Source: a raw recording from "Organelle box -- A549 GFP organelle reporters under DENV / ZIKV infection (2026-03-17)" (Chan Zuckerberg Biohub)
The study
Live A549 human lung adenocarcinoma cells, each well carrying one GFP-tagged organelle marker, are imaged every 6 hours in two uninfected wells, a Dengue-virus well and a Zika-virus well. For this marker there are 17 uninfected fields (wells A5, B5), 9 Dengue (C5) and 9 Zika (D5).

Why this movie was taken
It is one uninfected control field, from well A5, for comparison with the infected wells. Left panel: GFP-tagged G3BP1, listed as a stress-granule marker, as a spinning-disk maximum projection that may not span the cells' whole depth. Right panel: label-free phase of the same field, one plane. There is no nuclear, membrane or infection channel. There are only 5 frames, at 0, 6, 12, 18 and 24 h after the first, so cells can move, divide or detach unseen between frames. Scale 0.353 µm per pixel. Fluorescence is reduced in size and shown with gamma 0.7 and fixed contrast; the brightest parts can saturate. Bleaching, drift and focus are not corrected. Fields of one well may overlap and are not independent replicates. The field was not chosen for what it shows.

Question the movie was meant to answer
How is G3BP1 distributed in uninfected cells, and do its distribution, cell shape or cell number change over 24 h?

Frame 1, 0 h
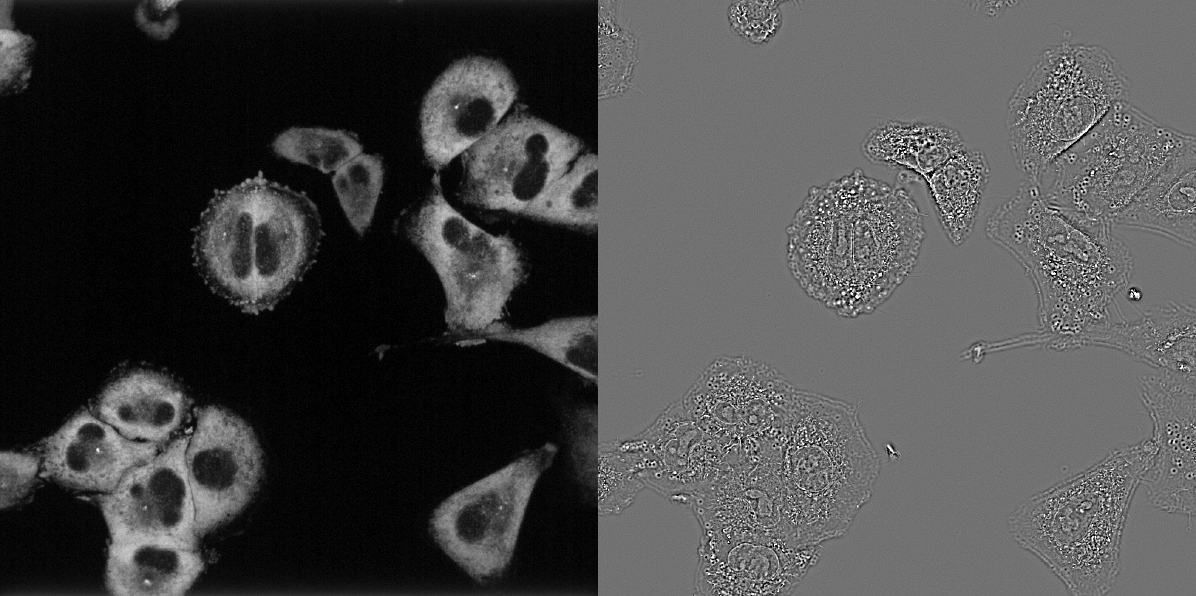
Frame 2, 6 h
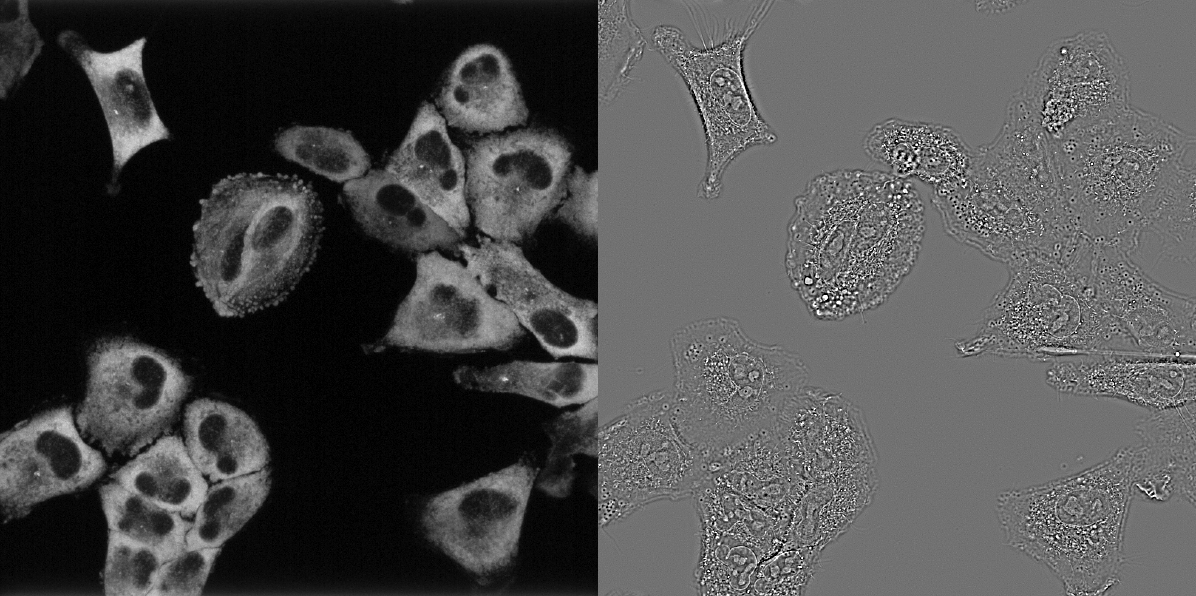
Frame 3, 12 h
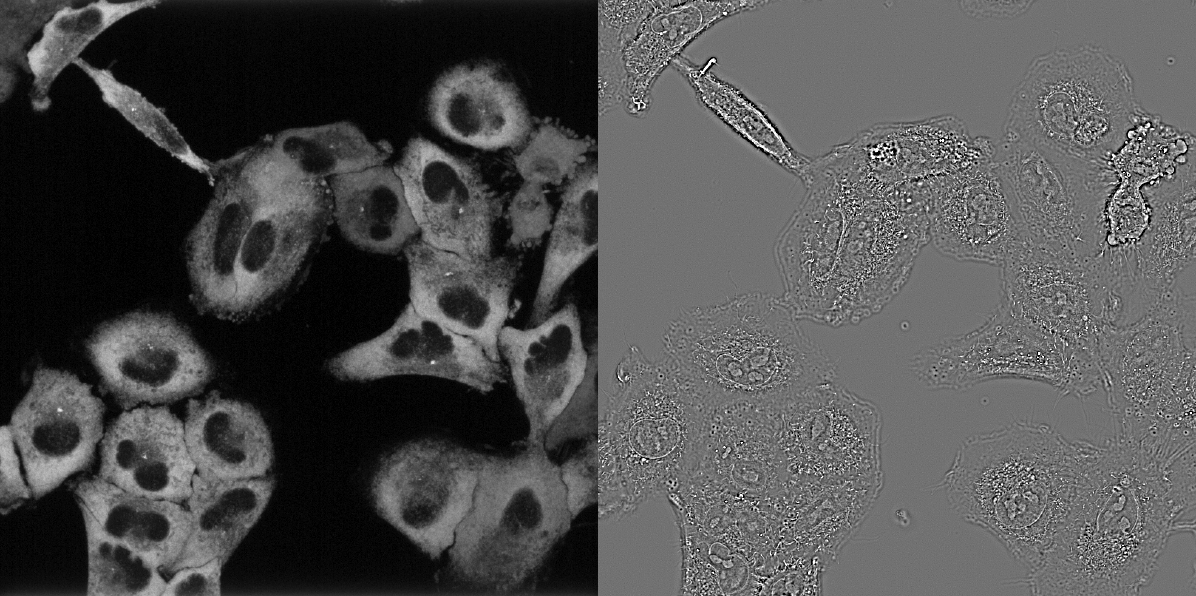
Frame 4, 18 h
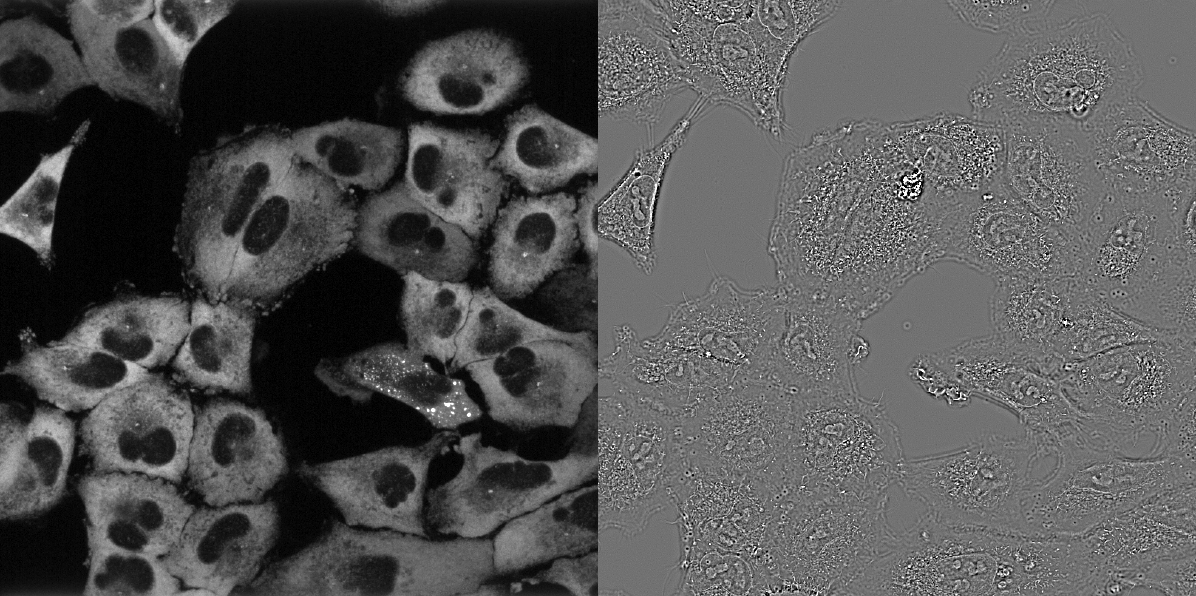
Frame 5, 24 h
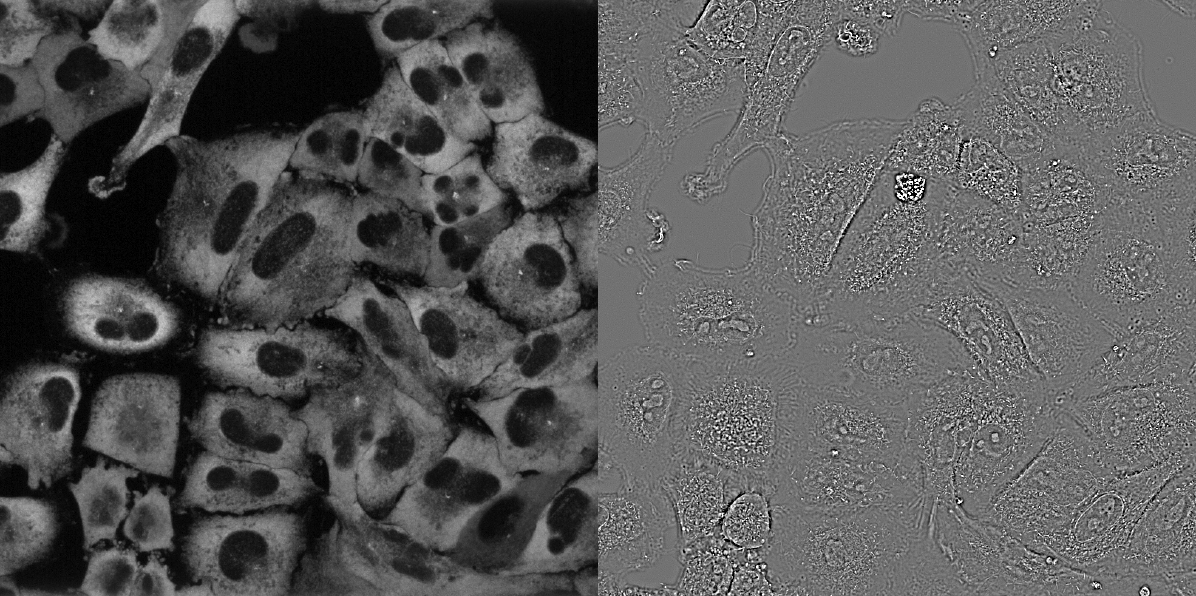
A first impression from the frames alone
One uninfected cell fills with G3BP1 granules while touching neighbours stay diffuse. Seen: at 18 h this cell holds some 50 to 80 bright cytoplasmic puncta; adjoining cells hold a few at most. No comparable cell is present at 12 h or 24 h. Established: stress granules can assemble within about an hour and dissolve within hours, so the whole episode could fall between frames. Inference: a cell-intrinsic or very local trigger, such as detachment, membrane damage, RNase L activation or failed division, pushed one cell past the condensation threshold. It matters because it sets a spontaneous background for scoring infected wells. Cross-contamination by virus is unlikely but not tested, since there is no infection channel.

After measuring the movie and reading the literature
One lone control cell fills with protein granules
In one uninfected control field, one ragged-edged lung cancer cell at 18 h is crowded with dozens of G3BP1 spots resembling those in dengue- and Zika-infected wells, while its five nearest neighbours are not; no such cell was seen in three other control fields, and the cause is untested.

The tests that would give this observation a cause cannot be run here: there is no viability dye, second granule marker, viral stain or imaging faster than 6 h. What follows is a sighting of one cell.

At 18 h, one tapered cell beside the central gap is crowded with bright G3BP1 spots; 0 of 5 adjoining cells is. It is the only such cell in 20 control field-frames from 4 fields. The other 13 control fields were not examined. I count 97 blobs, but about half are only 1-2 pixels; the first reader's 50-80 is reasonable. A strict detector finds 18 spots in its densest disc, at most 6 in the movie's other frames and at most 10 in three other control fields. The same detector reaches 35 in a Zika and 31 in a Dengue field.

Not every measure agrees. Regions with eight or more spots, large-blob counts, saturated pixels and my first detector did not separate this cell from control cells. The difference lies in many small spots together and in the share of signal above background, 0.185-0.19 against 0.057-0.099. The flagged control discs, when viewed, held ordinary cells with single dots or texture.

Could the data handling have made it? Maximum projection can stack debris or spots from several depths onto one cell, and reduction in size and gamma affect apparent size and number. They cannot make one granular cell among smooth neighbours in the same frame. The 6 h spacing means onset and end were not seen.

The cell also has a dim ragged skirt, refractile vesicles and vacuole-like holes at its left end, with an intact-looking nucleus. I lean to condensation in an injured or stressed cell, at only about 40%. Other damaged control cells lack granules, several granular cells in infected wells lack damage, and the largest spots lie away from the damaged end. The refractile material may be debris. Condensation without injury, stray virus and non-RNP material remain open. Spot count and signal share lie within the infected-well range, so appearance does not identify the trigger.

A non-granular tapered cell stands at the site at 12 h and another cell near it at 24 h, but neither can be identified with this one. That the episode fell wholly between frames is therefore not shown.

The record reports no result. The nearest paper opened shows stress granules after endolysosomal damage; spontaneous granules are reported in mouse liver. What is left as new is one case in an untreated A549 culture. It is a reason to score control wells too, not a measured background rate.

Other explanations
(1) Condensation with no injury (sporadic dsRNA sensing, stress after division, other cell-intrinsic stress), about 30%. For: intact-looking nucleus, isolated event. Against: damage features present. Untested.
(2) Stray virus or virus-derived dsRNA, about 15%. For: blob count and signal fraction lie in the infected-well range (26-32 against 11-47; 0.185-0.19 against 0.075-0.22) and 18 h matches the infected wells. Against: no second granular cell at 24 h or in the three other control fields. Untested: no infection channel.
(3) Not RNP granules (GFP aggregates, lysosomal or autofluorescent material in a dying cell, or debris above it), about 15%. For: single channel, many 1-2 pixel spots beside vesicles. Against: the largest spots are away from the vesicles and resemble those of infected-well cells. Untested.
(4) Display, focus or noise alone, under 1% for the granular cell as such, though some of the smallest spots may be noise.

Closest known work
Passages only were opened in each paper.
Nearest for the cause: PMC10686833 (opened): endolysosomal damage induces stress granules that plug the membrane. Same: G3BP1 granules with damage. Differs: chemical damage, macrophages and U2OS. Left as new: one untreated A549 cell, cause untested.
Nearest for granules without applied stress: PMC6399301 (opened): small spontaneous stress granules in mouse liver. Differs: tissue, circadian.
PMC7008361 (opened): small round RNase L-dependent G3BP1 bodies in A549 after poly(I:C). Same: cell line. Differs: trigger.
PMC8976915 (opened): G3BP1 granules in uninfected bystanders of infected cells. Differs: no infected cell is meant to share this well.
PMC12978184 (opened): G3BP1-GFP knock-in A549 form granules under oxidant, partly reversible over hours. Differs: whole culture treated.
PMC10653888 (opened): eIF2α phosphorylation after 12 h, peaking at 24 h, in DENV4/ZIKV-infected A549; fits the late granules in infected wells.
PMC8177694 (opened), PMC13374510, PMC11185092: background; no such event in the passages returned.

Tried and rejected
Loose detector: did not separate this cell from control frames. A second one did, in the output shown, but it counted cytoplasmic texture heavily, with control discs up to 62. Region counts at 8 or more spots: did not separate control 1_6 from this frame. Tracking to 12 h and 24 h by eye: ambiguous. Single-point neighbour sampling and the nuclear/cytoplasmic ratio (0.28): not used, since some points hit gaps and the 12 h cell may be another cell. Searches for spontaneous granules in unstressed cultured cells: no report of such a single-cell event in titles and abstracts. No calls were left for further tests.

